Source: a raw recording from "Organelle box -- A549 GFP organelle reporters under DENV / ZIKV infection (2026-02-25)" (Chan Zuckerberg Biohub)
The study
Live human lung adenocarcinoma A549 cells, each well carrying one GFP-tagged organelle marker, were imaged in 3D every 6 h on a spinning-disk confocal in two uninfected wells, one dengue-infected well and one Zika-infected well.

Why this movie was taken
It is one field of many in a systematic collection of organelle reporters under infection, not chosen for what it shows; it may be uneventful. It comes from dengue well C2 (9 fields with this marker, which may overlap and are not independent replicates). Left: GFP-tagged MAP1LC3B, a marker for autophagosomes, as a maximum projection that may not span the whole cell depth, gamma 0.7, fixed contrast, brightest parts can saturate. Right: label-free phase of the same field, one plane, reconstructed from brightfield. There are only 4 frames, 0, 6, 12 and 18 h after the first; filming began a few hours after virus was added, dose not given. Scale 0.352 µm per pixel. No channel reports which cells are infected. Bleaching, drift and focus are uncorrected, and cells can move, divide or detach unseen between frames.

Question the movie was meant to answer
Do the distribution and brightness of the MAP1LC3B reporter, and the shape and number of the cells, change over 18 h in a dengue-infected well, compared with uninfected and Zika wells?

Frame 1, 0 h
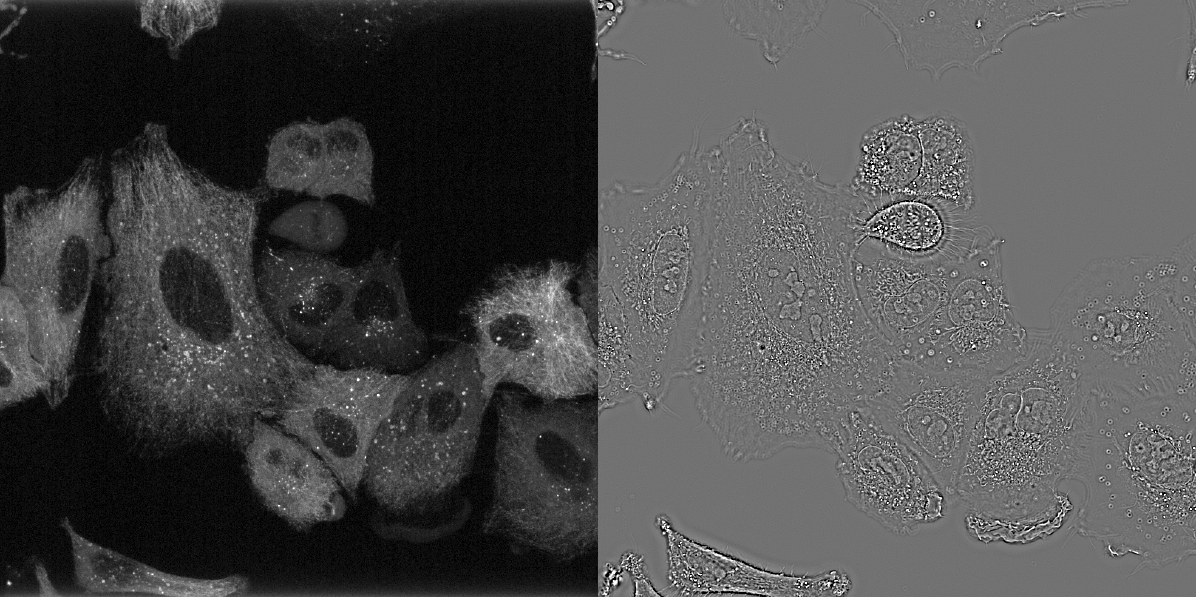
These A549 lung carcinoma cells carry GFP-tagged MAP1LC3B, which reports autophagy by its location. In other work, unlipidated LC3B is mostly soluble. When autophagy runs, it is conjugated to phosphatidylethanolamine on forming autophagosomes, and the diffuse pool condenses into puncta that move along microtubules and fuse with lysosomes. Puncta number reflects formation minus clearance, so a snapshot cannot give flux.

Here most LC3B is still diffuse in the cytoplasm, with nuclei darker. Spread cells also show fine fibres running toward their edges, probably microtubules, since LC3 was first identified as a microtubule-associated protein. The very large cell, perhaps polyploid given its big nucleus, gathers dozens of puncta beside that nucleus, where autophagosomes and autolysosomes commonly collect. Its dimmer neighbours have fewer, brighter clusters, and reporter level varies from cell to cell. Most cells are flat and adherent, but a compact, teardrop-shaped cell held by retraction fibres is most likely in metaphase: its LC3B is even, with no nuclear shadow, except for a dark bar across the middle where a column of dense bodies in phase marks the aligned chromosomes.

Dengue replicates on remodelled ER membranes and, in other studies, induces autophagy, including of lipid droplets, while also blocking autophagic degradation in A549 cells (PMC8540618). A few hours after virus addition, little viral product is expected. These puncta may be basal autophagy, and nothing identifies which cells are infected.

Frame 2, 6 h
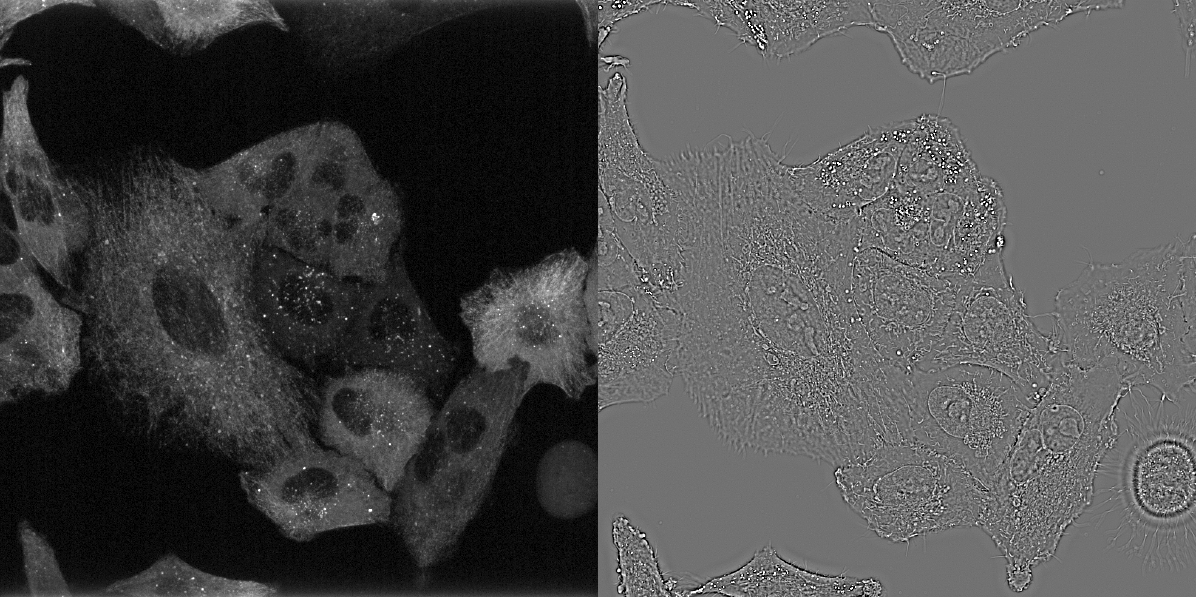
Autophagosome load has shifted in different directions from cell to cell, rather than rising across the field. The elongated cell farther along the cluster has lost most of its bright LC3B puncta. The very large cell has lost many of its own, including the cluster beside its nucleus, but its diffuse reporter is also about a fifth dimmer, which accounts for part of the fall. One dim neighbour instead carries moderately more puncta, now over its nucleus. Formation and lysosomal clearance are probably out of balance differently in each cell, though puncta over several nuclei could also mean the projection covers a different depth.

The teardrop cell has most likely completed its division: its position is filled by flat, spread cytoplasm with nuclei enclosed again, at least two of them, and LC3B excluded from them. Where a flat cell lay at the outer edge of the cluster, there is now a round one with even LC3B, no visible nuclear exclusion, and radiating retraction fibres. It is probably mitotic, with its nuclear envelope open, although death cannot be excluded. Nothing here is specific to dengue.

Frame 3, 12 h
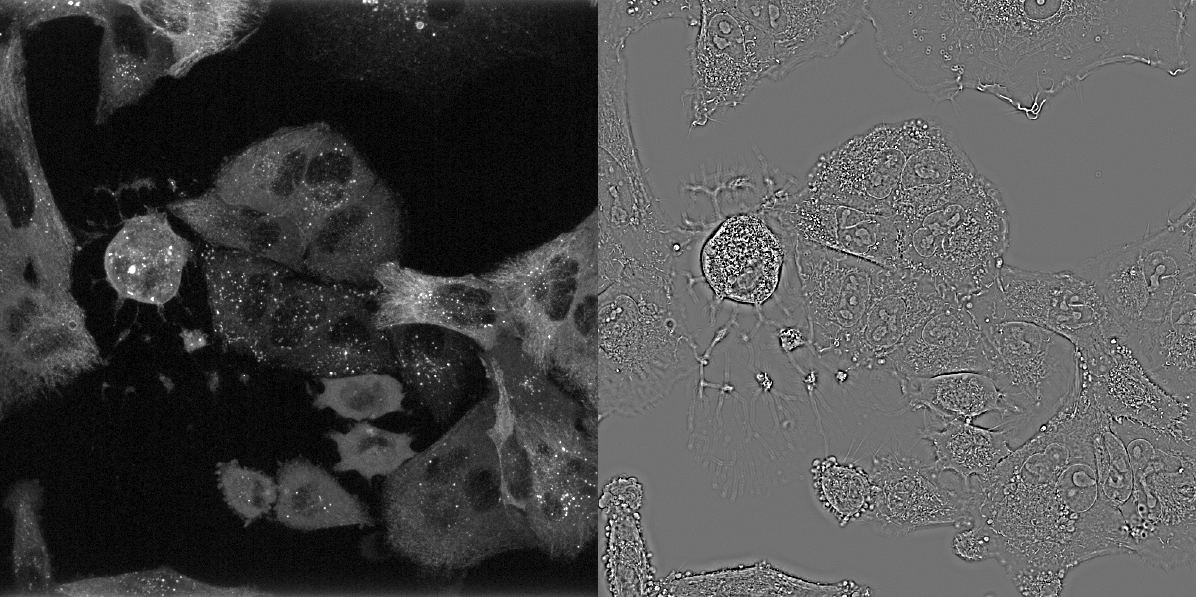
The very large cell has let go of most of its substrate and contracted into a ball about 30 µm across, leaving retraction fibres and lumps of cytoplasm over its former footprint. Its LC3B is now concentrated, with large bright clumps and coarse granularity in phase. Mitotic rounding of a polyploid cell could do this, but an outlined, nucleus-like body still seems to lie inside the ball, and cytoplasm has been shed, so collapse or early death is more likely. Dengue as the cause is only a guess.

Elsewhere the population is dividing: two flat cells beside it have probably each been replaced by a pair of small cells with matched reporter levels, the upper pair still touching at a narrow point. The upper pair has almost no puncta, as other studies report for mitotic cells (PMC7138195); the lower pair has regained or kept a few.

The two dim neighbours have probably divided too, since about four dim cells with smaller nuclei now stand where two were. That dim sheet holds nearly twice as many bright LC3B puncta, spread through the cytoplasm, so autophagosomes there are forming faster or clearing more slowly. The earlier round cell's place is filled by flat cells, which fits mitosis, though its descendants cannot be traced.

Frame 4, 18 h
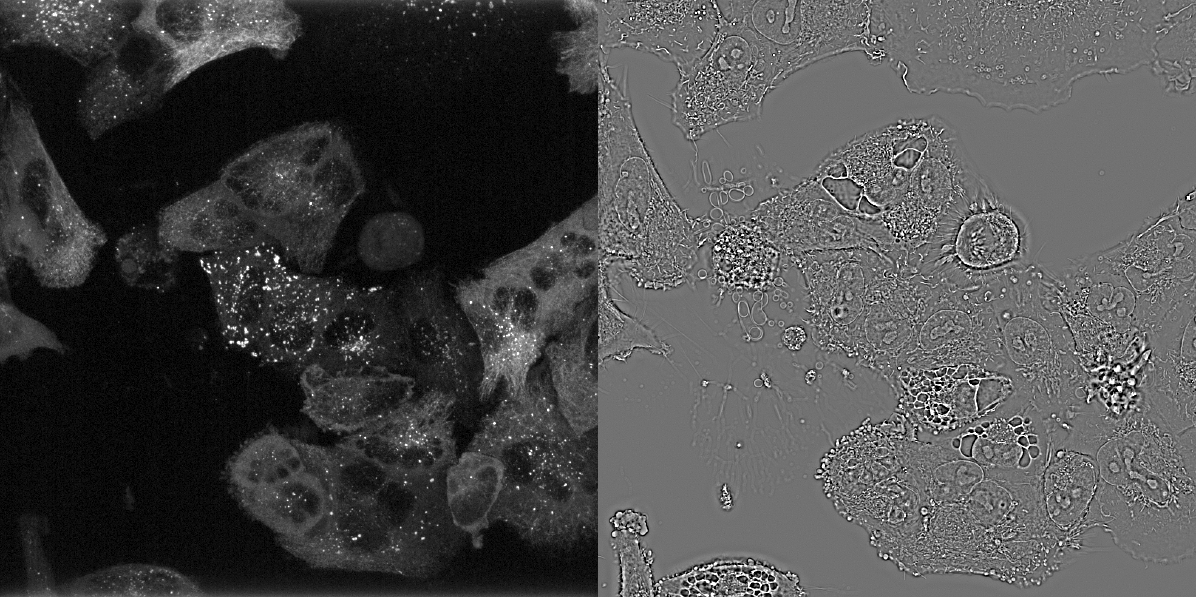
The very large cell has most likely died: its rounded body is now a coarsely granular remnant that has lost nearly all its diffuse LC3B, as expected if its membrane leaked, and many retraction fibres around it have given way to empty, ring-like membrane vesicles. That makes mitotic rounding very unlikely.

The dim cytoplasm around the two nuclei nearest the remnant, either two adjacent cells or one binucleate cell, has pushed furthest along the autophagy pathway. Its bright LC3B puncta are about two and a half times as many as at 12 h, and larger, some clustered at the cell edge, while the next dim cell gathers its puncta beside the nucleus. This build-up suggests autophagosomes outpacing lysosomal clearance, perhaps from a late-stage block. A cell at the field's edge is also rich in bright puncta.

Several other cells have developed large clear vacuoles, including those where the upper small pair lay. The larger vacuoles exclude cytosolic LC3B and lack obvious LC3B rims, so they are probably swollen endosomes, macropinosomes or ER rather than autophagosomes. Dengue could drive both changes, but stress could too, and nothing here shows which cells are infected. Meanwhile a new round cell with even, dim LC3B, retraction fibres and a row of dense, chromosome-like bodies is probably mitotic.

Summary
LC3B is mostly diffuse in these A549 cells until autophagy lipidates it onto autophagosomes, which lysosomes then clear, so puncta show the balance of formation and clearance. At 0 h most cells had diffuse reporter, some also on fine fibres, probably microtubules. The very large cell held many puncta beside its nucleus, and a teardrop cell was most likely in metaphase. By 6 h the teardrop cell's place held flat cells, the very large cell had lost many puncta and an elongated cell most of its own, while a dim neighbour gained some. By 12 h the very large cell had contracted into a ball with LC3B clumps, leaving retraction fibres, and by 18 h it was a dim granular remnant, most likely dead. Its two dim neighbours had probably divided by 12 h as their puncta multiplied. By 18 h puncta were largest and brightest around the two nuclei nearest the remnant, fewer in the next dim cell. The population kept dividing, with round cells at 6 and 18 h and small pairs at 12 h. Between 12 and 18 h several cells developed large clear vacuoles. Cell identities across 6 h gaps are inferred.

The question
This movie answers it partly. LC3B distribution does change: bright puncta per cell area fall at 6 h and by 18 h reach about 1.8 times the starting level, mostly in a few cells. In three uninfected fields the same measure fell by about a fifth to a quarter; it rose about a tenth in a second dengue field and in one Zika field. Diffuse brightness is about a fifth lower by 18 h, which cell turnover, focus or bleaching could explain. Shape changes include rounding and spreading at division, the collapse at 12–18 h and vacuolation at 18 h. Large clear vacuoles also appeared in the second dengue field and the Zika field but not in the three uninfected ones. Cells covered about 60% of this field throughout, while uninfected fields filled from 54–65% to 83–94%; migration across the edges prevents a reliable net count. The pattern fits an infection effect, but dengue cannot be credited to any cell because infected cells are unmarked, and a handful of fields from single wells is little. All fields should be scored.

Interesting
1. Several separate cells became vacuolated between 12 and 18 h, including probable post-mitotic ones, and similar cells were seen only in infected wells among the fields compared. Swollen ER, macropinosomes or endosomes are possible; Zika causes ER-derived vacuolation in other work (PMC9555206). The change is clear, its origin and cause are not. Test with ER and LAMP1 reporters, dextran uptake, viral antigen staining and more uninfected fields.

2. Bright puncta built up around a pair of nuclei, probably after a division, while other cells stayed diffuse. Infected cells might have a late-stage block, as reported for dengue in A549 cells (PMC8540618); poorly acidified lysosomes would also spare GFP from quenching. Rapid autophagosome formation fits too. The heterogeneity is clear, the mechanism a guess. Test with tandem mCherry-GFP-LC3B, bafilomycin and antigen staining of the same cells.

3. The very large cell lost puncta by 6 h, before collapsing. Falling autophagosome formation might precede death, but clearance, projection depth or its overall dimming might explain the loss, and the elongated cell lost more without visibly collapsing by 6 h. With one cell, confidence in a link is low. Test by imaging many polyploid cells every few minutes with caspase and membrane-leak dyes, infected and uninfected.

